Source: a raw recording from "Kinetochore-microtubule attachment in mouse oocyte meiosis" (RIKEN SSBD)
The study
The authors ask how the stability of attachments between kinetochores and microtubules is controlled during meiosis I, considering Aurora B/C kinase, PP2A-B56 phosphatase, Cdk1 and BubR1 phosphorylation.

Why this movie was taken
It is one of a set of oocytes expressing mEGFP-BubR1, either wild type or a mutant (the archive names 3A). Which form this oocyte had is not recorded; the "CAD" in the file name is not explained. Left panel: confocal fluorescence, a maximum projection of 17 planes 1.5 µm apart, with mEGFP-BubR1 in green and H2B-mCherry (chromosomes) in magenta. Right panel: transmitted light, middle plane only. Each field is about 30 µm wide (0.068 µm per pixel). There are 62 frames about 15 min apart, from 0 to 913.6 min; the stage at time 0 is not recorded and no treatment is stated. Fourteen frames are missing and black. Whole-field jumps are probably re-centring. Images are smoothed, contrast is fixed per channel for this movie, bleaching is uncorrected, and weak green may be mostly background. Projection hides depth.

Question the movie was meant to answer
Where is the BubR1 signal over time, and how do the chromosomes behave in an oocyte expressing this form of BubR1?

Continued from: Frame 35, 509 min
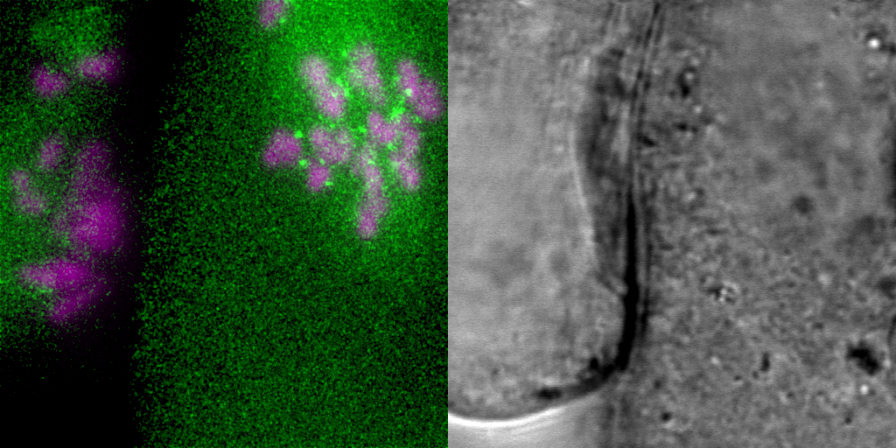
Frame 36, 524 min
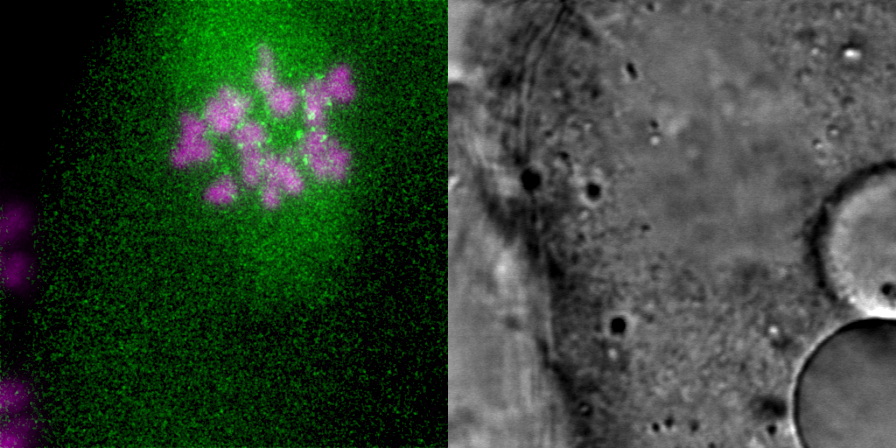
The oocyte's chromosomes are still in a prometaphase II-like arrangement, now a ring about 11-12 µm across around a chromosome-poor centre, with no plate. BubR1 foci mostly face this interior, while the arms of several outer chromosomes point away, strengthening the idea of engagement with central microtubules. The foci are nearly as numerous and as bright as at 509 min, roughly 17 against 20, so kinetochores have not clearly unloaded BubR1. They cluster mainly on one side, which could reflect depth or orientation. Their persistence fits kinetochores that are still immaturely attached.

Diffuse BubR1 extends on opposite sides of the ring, roughly within a granule-poor zone, perhaps along a forming spindle axis, although tubulin is unlabelled.

The whole group is now apparently in view, with about 14-16 H2B bodies, several overlapping. An equal division predicts 20 dyads, so hidden chromosomes or unequal segregation both remain possible. Polar body chromatin still lies in separate clumps along at least 17 µm, so its dispersed arrangement persists, but most of it is outside the field.

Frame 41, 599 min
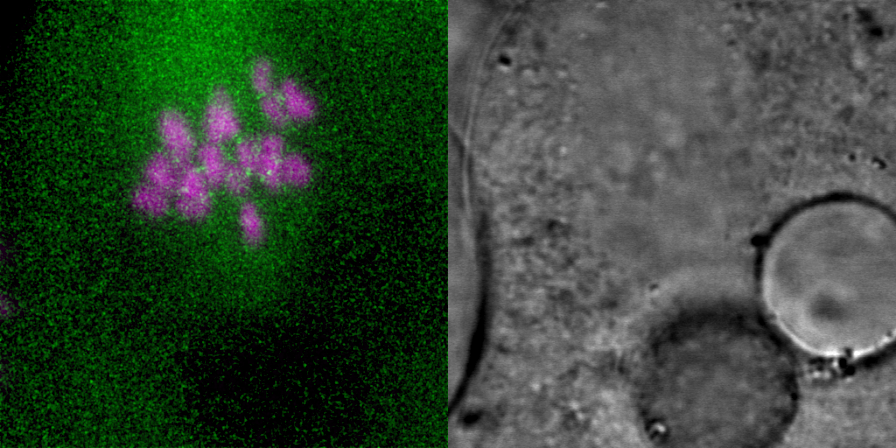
The oocyte's kinetochores have lost much of their concentrated BubR1, probably because they are gaining microtubules as the meiosis II spindle matures. Strong foci among the chromosomes have fallen from about 14 at 524 min to about three, though some ten weaker ones remain on the inner chromosomes, while H2B stays bright. Diffuse BubR1 has dimmed only slightly around the group, so lower protein levels or changed focus may contribute, but the foci have faded more. In other work, congression in mouse prometaphase II takes about 70 min and ends with stable attachments (PMC6680117), which fits a partial loss here. About 75 min passed unseen, so its time course is unknown.

The chromosomes have also partly filled the ring's empty centre, forming a loose, slanted band with diffuse BubR1 on opposite sides, as expected for congression on a bipolar spindle. Spindle rotation could produce the same projection. The group still spans about 12 µm, with one chromosome clearly apart on one side and a few set off at one end, so no tight metaphase II plate exists. About 14-16 bodies remain countable, leaving the chromosome number unresolved. Polar body chromatin is almost entirely outside the field.

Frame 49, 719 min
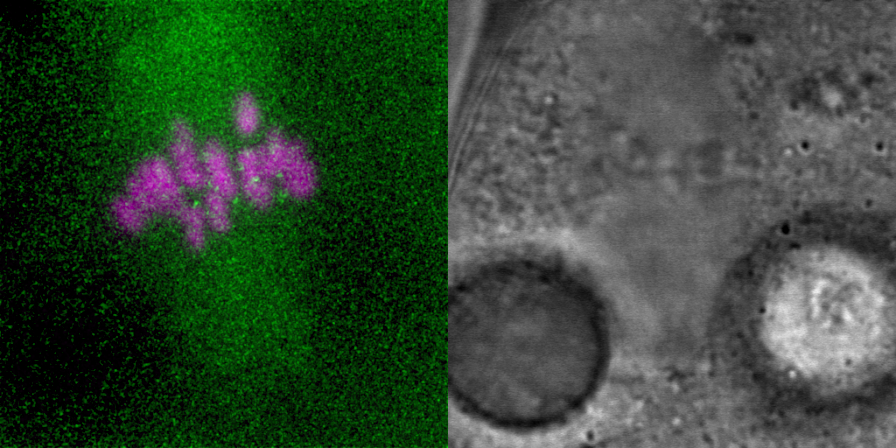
The oocyte holds its chromosomes in a loose metaphase II-like array that tightens slowly and unevenly. Between 614 and 644 min the group is about 11 µm deep, and one or two chromosomes stand off its lower side, two clearly at 629 and 644 min. These then lie closer to the rest, and the depth falls to about 9 µm by 674-689 min before one chromosome stands off again at 704 min. By 719 min the main group is a band about 13 µm long and 7-8 µm deep, with many chromosomes elongated across it and one now apart on the upper side. Stragglers rejoining would narrow the group in this way, but a spindle turning edge-on may explain it as well as congression.

Diffuse BubR1 now extends farther on the lower side, within a granule-poor zone reaching both ways from the band, which suggests a bipolar spindle near the imaging plane. No anaphase II is evident; in other work, oocytes arrest at metaphase II.

Small BubR1 foci persist, some six to ten in each frame through 719 min, without further clear loss. Some kinetochores probably still lack fully mature attachments.

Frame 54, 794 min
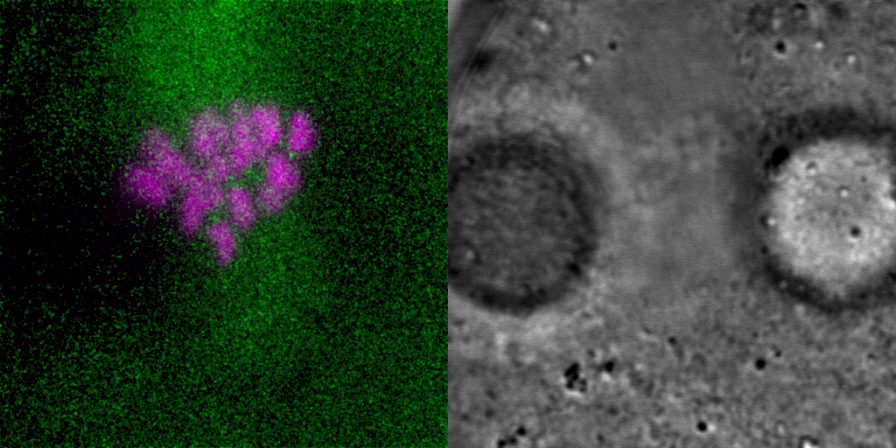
The oocyte remains in a metaphase II-like state, on a spindle that is probably rocking, with no anaphase II. Its chromosome band loosens slightly at 734 min, opens by 749 min into an array about 13 by 12 µm with roughly 15-17 H2B bodies, is narrow and slanted again at 779 min, then broadens by 794 min. Such reversals suit a loose plate viewed from changing angles better than repeated congression and collapse. Diffuse BubR1 agrees: on the lower side it is weaker in the open view and extends farther in the narrow one, as if the spindle axis returned toward the imaging plane.

Small chromosomes still stand slightly apart at two edges, so full alignment is unproven. BubR1 at kinetochores has fallen further, from about seven foci at 719 min to two to four faint specks, close to what this recording can resolve. That fits maturing attachments, although haze could hide weak foci.

The two large round bodies, perhaps injection oil droplets, now flank the spindle zone and may be nudging it.

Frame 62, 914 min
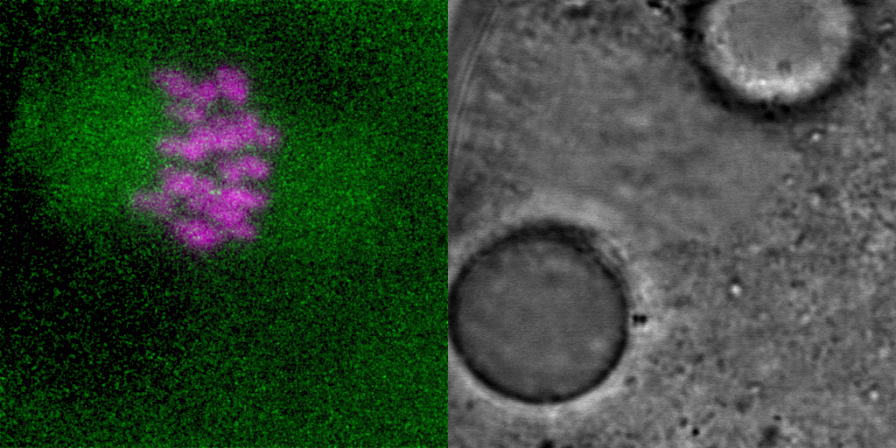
The oocyte appears held in a metaphase II-like state while its spindle turns as a unit. By 824-839 min the chromosomes form an edge-on band, and from 839 to 914 min the band swings roughly 60° in one direction, more than 40° of it in the first 30 min, with the diffuse BubR1 zones on its two flanks turning with it. One flank now reaches toward the nearby cortex, so the presumed spindle axis goes from oblique to nearly perpendicular to the cortex in projection. In other work, metaphase II spindles are held parallel to the cortex and turn perpendicular only at anaphase II (PMC8448345), yet no sister separation is visible here. The two round bodies circle the same way, but the line joining them turns only about 30° and the visible cortex hardly at all, so the spindle is not simply riding on a rolling cell. Cytoplasmic flow or forces on the spindle itself are possible.

The band stays about 12 µm long, while its depth increases from about 6 to 8-9 µm, so it probably tips slightly or loosens as it turns. Many chromosomes are drawn out along the presumed spindle axis, which supports bipolar attachment. Its edges remain ragged, and one chromosome projects toward the cortex-side pole, so alignment is imperfect.

BubR1 persists only as a few faint specks inside the band, consistent with largely mature attachments. The oocyte therefore divided once and loaded BubR1 in both meiotic divisions, but homologue segregation accuracy and phosphatase recruitment remain untested.

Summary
Bivalents must attach their homologous kinetochores to opposite poles of a spindle built without centrosomes. In other work, BubR1 marks kinetochores lacking mature attachment and can recruit PP2A-B56, which opposes Aurora B/C, although BubR1 that cannot reach kinetochores still supports attachment in oocytes (PMC7072534). Here the chromatin condensed between 0 and 30 min as BubR1 loaded onto kinetochores. The bivalents formed a ring by 45-60 min with many kinetochores facing inward, then became a loose, partly parallel array at 165 min. From 180 min the spindle tilted end-on: diffuse BubR1 shrank from a long zone to a round one, and the bivalents showed as a rosette, with 20 separate bodies at 255 min. Distinct BubR1 foci fell from about 30 at 225 min to a dozen at 255-270 min and almost none from 329 min. Anaphase I probably fell unseen between 389 and 434 min, and chromatin lay on both sides of the polar body boundary by 494 min. BubR1 was on the oocyte's kinetochores again at 509-524 min, weaker by 599 min and near the detection limit after about 734 min. The chromosomes ended in a ragged band, probably metaphase II, without visible anaphase II.

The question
The movie answers this partly. BubR1 is clearly at kinetochores from 30 to 225 min (165 min is a good example) and again at 509-524 min. Foci are weaker and fewer at 255-315 min, nearly absent at 329-389 min, and reduced but present from 599 to 719 min, while diffuse BubR1 stays around the chromosomes. The bivalents individualise and probably align on a plate seen end-on, but no tight edge-on metaphase I plate is seen. The oocyte very probably divides once and holds a metaphase II-like band by 824-914 min. Anaphase I was missed, only about 14-16 oocyte chromosomes could be counted at 524 min against 20 expected, and tubulin is unlabelled. Accurate segregation, attachment stability and any effect of this BubR1 form therefore cannot be judged without its identity and controls.

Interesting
1. Most BubR1 foci go by 255 min, yet homologues are not clearly separating at 389 min. Attachment may mature, and checkpoint signalling fall, well before anaphase. Two other oocytes of the set, of equally unrecorded form, vary: in L9 foci fell between about 374 and 464 min and homologues had parted by 494 min, while L11 kept many foci to 434 min and had not divided by 959 min. In L9 foci stayed weak when the plate turned edge-on, so viewing angle alone need not explain such loss. I am fairly sure of the delay here, less of its cause, because haze could hide foci. Imaging BubR1 with Mad2 and securin, and testing cold-stable microtubules at these times, would separate attachment from anaphase timing.

2. Diffuse BubR1 persists in the organelle-poor spindle zone, flanking the band at 914 min. It could be a spindle-associated pool, or soluble protein where organelles are excluded. I am confident of the enrichment but not of binding. Comparison with free mEGFP, photobleaching recovery and brief nocodazole treatment would test this.

3. From 839 to 914 min, chromosomes and flanking BubR1 turn roughly 60° together, bringing the spindle axis nearly perpendicular to the cortex in projection, whereas metaphase II spindles are normally held parallel to it (PMC8448345). The line joining the two round bodies turns only about 30° the same way. Flow may carry the spindle, or forces may act on it directly; I am sure of the turn but not of its driver. Tracking organelles and the cortex in three dimensions, with and without actin inhibition, would distinguish these from cell rolling.

